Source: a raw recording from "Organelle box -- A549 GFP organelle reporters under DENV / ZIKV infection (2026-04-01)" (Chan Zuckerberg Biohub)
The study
Live A549 human lung adenocarcinoma cells, each well carrying one GFP-tagged organelle marker (SEC61B, TOMM20, EEA1 or CLTA), were imaged in 3D every 6 h on a spinning-disk confocal. For CLTA the archive holds Dengue-infected, Zika-infected and uninfected wells, two of each.

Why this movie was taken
It is one of 18 Dengue fields with this marker, collected so that organelles and cell shape can be compared between infected and uninfected wells; it was not chosen for what it shows. Left: GFP-CLTA, marking clathrin-coated vesicles, as a maximum projection that may not span the whole cell depth (gamma 0.7, fixed contrast, brightest parts may saturate). Right: label-free phase reconstructed from brightfield, one plane. Four frames at 0, 6, 12 and 18 h after the first; filming began a few hours after virus was added, exact delay and dose not given. 0.352 µm per pixel. No channel reports which cells are infected. Cells can move, divide or detach unseen between frames; bleaching, drift and focus are uncorrected. Fields of one well may overlap and are not independent replicates.

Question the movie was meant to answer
In a well given Dengue virus, do the clathrin marker's distribution and the cells' shape, number or arrangement change over 18 h, and how does this compare with the uninfected and Zika wells?

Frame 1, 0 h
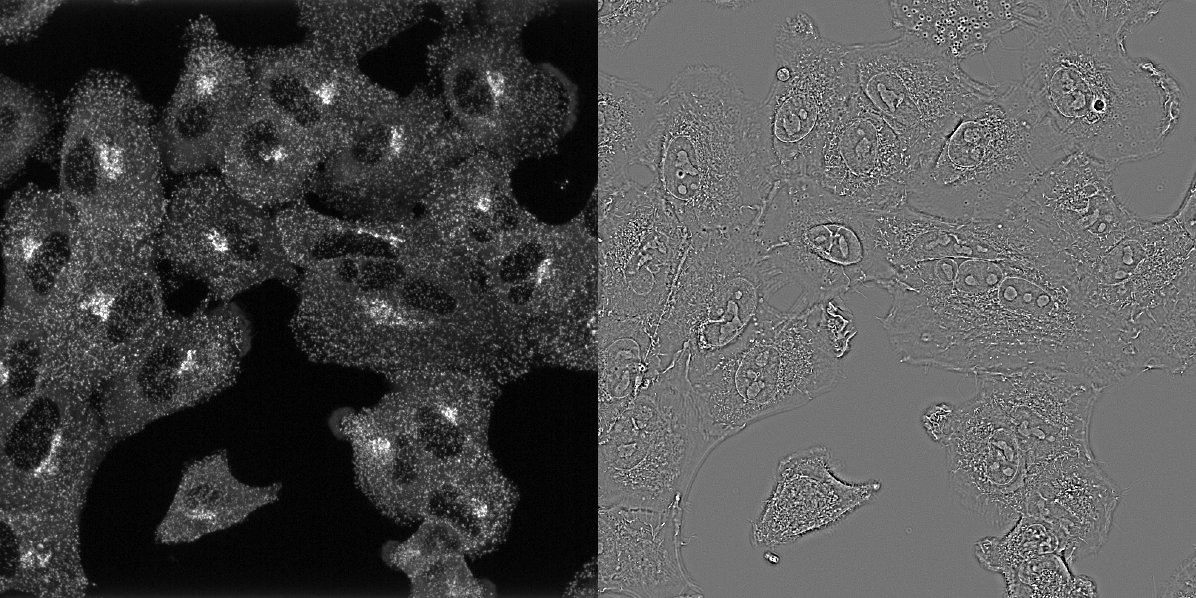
These A549 lung epithelial cells are running ordinary clathrin traffic, and nothing yet marks any of them as infected. Clathrin light chain A binds the heavy chain in triskelions, which assemble into coats that bud cargo from the plasma membrane, the trans-Golgi network and endosomes, then disassemble into a cytosolic pool. All three show here: puncta scattered across each cell, probably surface pits and coated vesicles with some endosomes; a dense cluster beside most nuclei, probably trans-Golgi and nearby endosomal coats; and a diffuse haze of unassembled protein that leaves the nuclei dark.

In other work, dengue virus commonly enters by clathrin-mediated endocytosis, fuses from acidified endosomes and replicates on ER membranes. Filming starts hours after virus addition, so much of the first entry may be over; the movie mainly probes later effects on trafficking and cell health.

The cells form a spread, incomplete sheet with distinct nuclei and nucleoli. At one free margin a thin lamella carries haze but few puncta, suggesting active protrusion. A lone angular cell is compact and granular with a weaker cluster, and one cell at the top edge is full of round vesicles or droplets. Either could reflect stress or normal variation, so they serve as baseline rather than evidence of infection.

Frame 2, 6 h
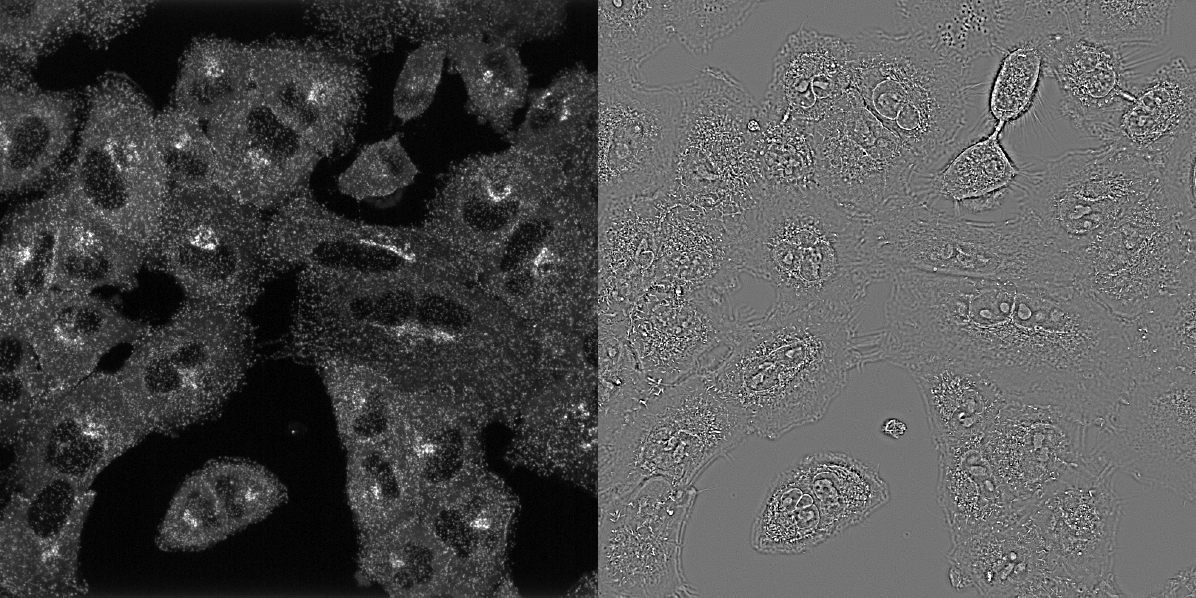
The cells are still moving and probably dividing, while clathrin traffic stays broadly intact. Two compact cells joined by a thin bridge, with fine retraction fibres around them and almost no juxtanuclear cluster, look like daughters finishing division. Two other pairs share shorter links, one of them where a single cell stood before. Mitosis itself fell between frames, so migrating cells tethered together remain possible.

The isolated angular cell's position now holds a smoother, spread body with two lobed nuclei, each with its own clathrin cluster, and a curved seam of CLTA puncta between them. The seam suggests a boundary between two abutting daughters more than one binucleate cell, and lasting stress now looks less likely there.

Neighbouring cells have spread into the lower-right gap, while a space has opened around the bridged pair, as expected if they rounded up to divide. In the large multinucleate cell the clathrin cluster has narrowed into a band along its nuclei. The brightest clusters across the sheet have lost about a fifth of their intensity, while typical signal over the cells is unchanged and puncta dim only slightly. Uniform bleaching would not do that; coats may be dispersing, partly through division, or clusters may have left the imaged depth. None of this specifically indicates dengue.

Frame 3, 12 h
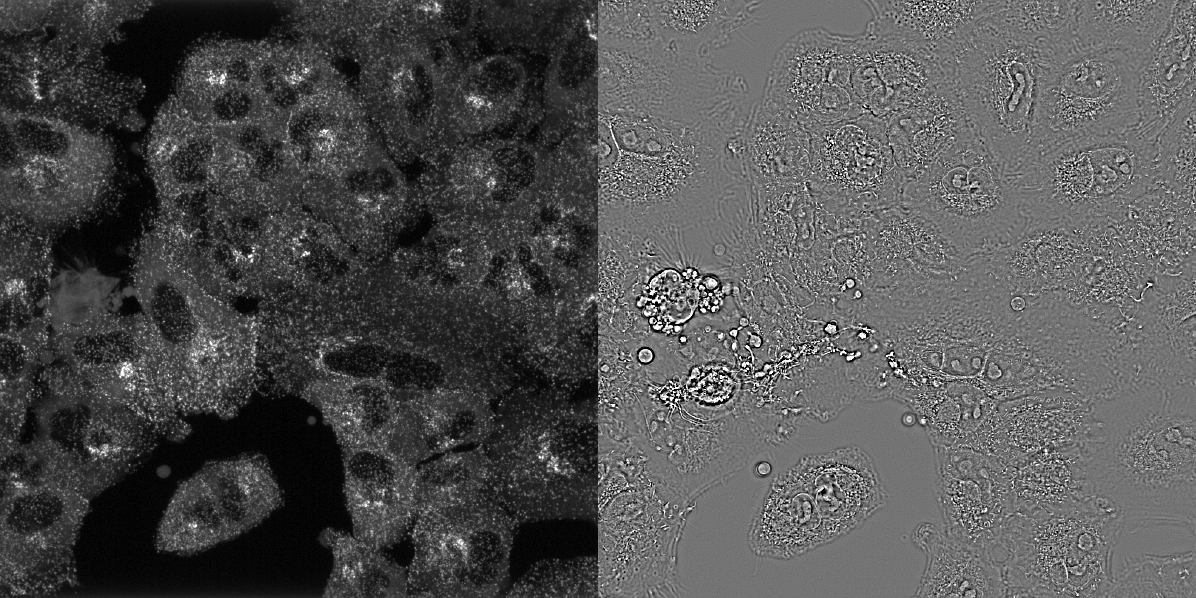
Two cells in the left part of the sheet are now dying, probably by apoptosis, while their neighbours keep assembling clathrin coats. Both are rounded and coarsely granular. One is ringed by blebs and anchored by retraction fibres; a trail of vesicle-like remnants runs across the adjacent sheet. In the blebbing cell CLTA is a smooth haze, about twice the usual haze of its neighbours, with roughly a tenth of their density of puncta. Its coats have probably disassembled and released their triskelions into a cell body thickened by rounding. Focus is a weaker explanation, because blebs and fibres are sharp in the same projection. The second has no clear matching signal; living, puncta-bearing cells lie at its position. Dengue can kill cells, but crowding or normal turnover could too, and neither cell is known to be infected.

The gap around the bridged pair has filled with flat cells, consistent with completed division and respreading. Beside the blebbing cell a new gap of about 640 µm² has opened, crossed by its retraction fibres, so the dying cell probably vacated part of it. The isolated body still holds two nuclei with a cluster on the outer side of each. It has not separated, and the seam is less clear, so paired daughters and a binucleate cell both remain possible. Juxtanuclear clusters persist in most cells.

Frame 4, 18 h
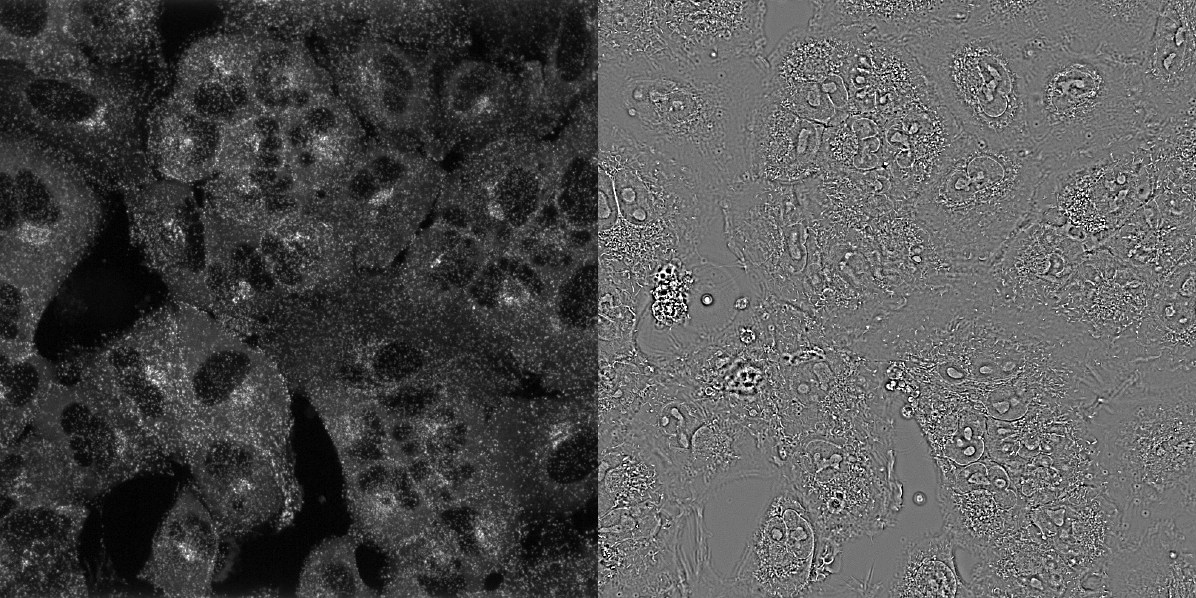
One dead cell now lies in an open gap while the rest of the sheet closes its spaces, and the survivors keep assembling clathrin coats. The blebbing cell has shrunk to a dense granular remnant beside a faint, smooth-walled balloon roughly 20 µm across. Its CLTA has fallen by about 90%, leaving a trace in the remnant and a very faint haze in the balloon. Its membrane has probably ruptured and leaked its cytosol, as in secondary necrosis, although partial detachment could also explain the loss. Neighbours have not covered the site: the gap there has widened from about 640 to 1,100 µm², partly as the corpse shrank. The second remnant is blurred and still lies above puncta-bearing living cells, consistent with extrusion.

Below, the sheet has advanced into the larger gap. A compact cell there has two nuclear profiles but one clathrin cluster, against two clusters in the isolated body before. Either that pair has parted, one partner joining the sheet, or its clusters have merged. Elsewhere, many clathrin-poor regions match lobed or multiple nuclei with nucleoli, some curved around a granular zone that holds the clathrin cluster.

Puncta persist, but the brightest juxtanuclear clusters have dimmed further and look looser. Trans-Golgi or endosomal coats may be dispersing, with some contribution from bleaching or imaged depth. Nothing in this field ties the clusters or the deaths to dengue.

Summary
Clathrin coats form on the plasma membrane, trans-Golgi and endosomes, package cargo, then return their triskelions to the cytosol. CLTA shows this cycle as scattered puncta, clusters beside nuclei and a diffuse haze. At 0 h the A549 sheet had compact, bright clusters in most cells. By 6 h cells had moved, and bridged pairs suggested recent division. The lone cell's position held two nuclei, each with a clathrin cluster and a seam between them, probably two daughters; a larger multinucleate cell had its clathrin in a band along its nuclei. At 12 h two neighbouring cells were rounded, granular and probably dying; the blebbing one had a strong smooth haze but almost no puncta. At 18 h it was a shrunken remnant that had lost about 90% of its CLTA, beside a smooth balloon, suggesting loss of membrane integrity; the second remnant lay over living cells. The sheet spread from about 71% to 92% of the field, though the gap around the first corpse widened. Surviving cells kept their puncta, while juxtanuclear clusters weakened and loosened.

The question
The movie answers partly. Over 18 h the brightest juxtanuclear clusters lost 36–40% of their intensity, while puncta lost about 14% and typical signal over the cells about 11%. Bleaching could explain the smaller losses, and blur would have weakened puncta more than clusters, so part of the cluster loss is probably redistribution or a change in depth within the projection. A second field of the same dengue well lost 32–37%, two Zika fields 16–31% and two uninfected fields 12–24%. The direction fits greater dispersal in the dengue well, but only one dengue well was measured and its fields may overlap, so this is a lead, not a proven effect.

Cell arrangement changed: gaps filled, and two cells probably died (12 and 18 h). Spreading into gaps occurred in the uninfected and Zika fields too, so it is not a sign of dengue. The second dengue field also had a collapsed cell with smooth CLTA haze at 12 h; no blebbing corpse was seen in the two uninfected fields, but such counts are too small to compare. Net cell number is uncertain because of overlap, multiple nuclei and movement across the field edges. No channel identifies infected cells.

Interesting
1. Lobed or multiple nuclei are grouped in parts of the sheet, most clearly at 18 h, some curved around a granular zone. Lobed nuclei already appear at 6 h in cells that have probably just divided, so faulty nuclear reassembly or failed division could contribute, as could crowding or fusion. In other cells, flaviviruses concentrate ER into perinuclear replication compartments (PMC10754076), which could perhaps press on a nucleus; nothing here shows that. Similar nuclei occur in a Zika field and, apparently less often, in uninfected cells, but this was not reliably counted. DNA, lamin and ER labels with staining for viral NS3 would separate these.

2. The two dying cells are close neighbours, with vesicle-like debris nearby. They could share a local stress, a lineage or an infection focus, or be neighbours by chance. Confidence in death is fairly high, in a link low. Caspase and permeability dyes, minute-scale imaging and staining for viral NS3 or envelope protein would test it.

3. At 18 h one cell has bright CLTA puncta along its free edge facing the gap, where phase shows a ridge. This could be clathrin plaques, adhesion turnover at a retracting edge, or simply folded membrane. Confidence is low. TIRF imaging with AP2 and paxillin, plus a membrane marker for thickness, would distinguish them.

